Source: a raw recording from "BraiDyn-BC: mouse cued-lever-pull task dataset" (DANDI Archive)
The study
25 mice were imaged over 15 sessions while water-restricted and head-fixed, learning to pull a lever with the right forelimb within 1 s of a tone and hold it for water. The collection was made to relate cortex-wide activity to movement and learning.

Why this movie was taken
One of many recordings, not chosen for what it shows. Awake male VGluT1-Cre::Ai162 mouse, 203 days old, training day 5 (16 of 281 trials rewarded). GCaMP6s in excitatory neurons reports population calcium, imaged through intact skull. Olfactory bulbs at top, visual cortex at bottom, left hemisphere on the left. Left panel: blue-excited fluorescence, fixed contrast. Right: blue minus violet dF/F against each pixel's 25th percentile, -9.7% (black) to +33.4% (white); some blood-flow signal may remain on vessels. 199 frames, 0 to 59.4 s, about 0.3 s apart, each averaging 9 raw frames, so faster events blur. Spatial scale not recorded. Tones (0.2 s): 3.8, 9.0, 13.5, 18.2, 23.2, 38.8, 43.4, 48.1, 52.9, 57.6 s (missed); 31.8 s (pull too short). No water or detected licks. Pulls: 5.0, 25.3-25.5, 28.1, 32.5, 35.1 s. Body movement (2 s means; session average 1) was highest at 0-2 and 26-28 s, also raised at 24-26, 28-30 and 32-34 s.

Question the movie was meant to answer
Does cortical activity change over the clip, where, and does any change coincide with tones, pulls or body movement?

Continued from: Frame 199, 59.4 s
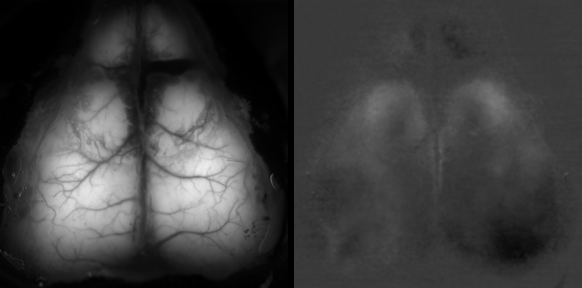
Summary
Excitatory neurons of both hemispheres moved together through recurring activity states, which shared thalamic, callosal or arousal-related drive probably synchronises. In one state, frontal motor and lateral, probably whisker, somatosensory cortex surged together (3.3, 7.8, 12.9-13.2, 14.7, 16.8, 38.1, 56.1 s); frontal cortex stayed high from about 39.6 to 43.5 s. Retrosplenial cortex joined variably, most strongly at 15.3-17.4, 41.1 and 55.5-56.4 s. Visual cortex often led as these surges faded (17.4-18.6, 57.0 s), but the handover was weak at 37.8 s and not fixed. In another state, medial parietal/posterior somatosensory foci and the olfactory bulbs were bright while frontal motor cortex was quiet (0-3, 26-29, 32.4-33.6 s, weakly 48.6-50.1 s); anterolateral frontal cortex usually rose as the foci collapsed. Parietal cortex also peaked at 21.3 s with the bulbs low. Frontal lows during strong movement owe much to the blood-flow correction, whereas the frontal low at 49.2 s and posterior low at 51.6 s also appear in uncorrected fluorescence.

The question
Yes for movement, only partly for the task. Activity clearly changes, mainly in medial parietal/posterior somatosensory, frontal-lateral, retrosplenial and visual cortex and the bulbs. Body movement coincides best: across the 2 s bins it correlates with parietal (about 0.8) and bulb (0.7) calcium and negatively with frontal calcium (about -0.5). The parietal and bulb links recur in this mouse on training day 3; the frontal one does not. Movement is not required, since parietal calcium reached about 20% in a still period at 21.3 s. Around pulls, parietal calcium rose a little on average (about 7%), but without a left-sided bias; the rise began before the 25.3 and 32.5 s pulls and was slight at 28.1 and 35.1 s. After tones no area rose consistently, but frontal calcium was about 6% lower in the following second than in the second before in 10 of 11 cases, a drop rarely matched when tone times were shifted. This is weaker without the 3.8 and 38.8 s tones, where a surge was already fading, so it may be partly coincidence. With five pulls, no rewarded trial and 2 s movement averages, cause cannot be established.

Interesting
1. Frontal motor and lateral somatosensory cortex repeatedly surge together without a pull or notable body movement. This could be a whisking or orofacial circuit, spontaneous arousal, or an interictal-like discharge of the kind reported in some other GCaMP6 lines (PMC5604087). I am sure of the recurrence but not its cause; the brain does not shift sideways and uncorrected fluorescence shows the surges, so movement is an unlikely source. Face video and pupil size aligned to each surge, with cortical field-potential recording, would separate these.

2. The parietal foci collapse as anterolateral frontal cortex rises (3.0-3.3, 29.4-30.6, 50.1-50.4 s, and for the weaker foci at 59.1-59.4 s), though not at 34 s. This may mark a change from trunk or limb feedback to orofacial action; confidence is moderate for the sequence, low for its meaning. Frame-rate limb and jaw tracking, then local silencing of the parietal foci, could test it.

3. The olfactory bulbs change partly independently of cortex, perhaps with sniffing. I am fairly sure they dissociate (at 21-22.5 s posterior cortex is active while they are below reference, and at 30.9-31.5 s they brighten before the parietal foci), but sniffing is a guess. Recording nasal airflow, and briefly blocking a nostril, would test it.

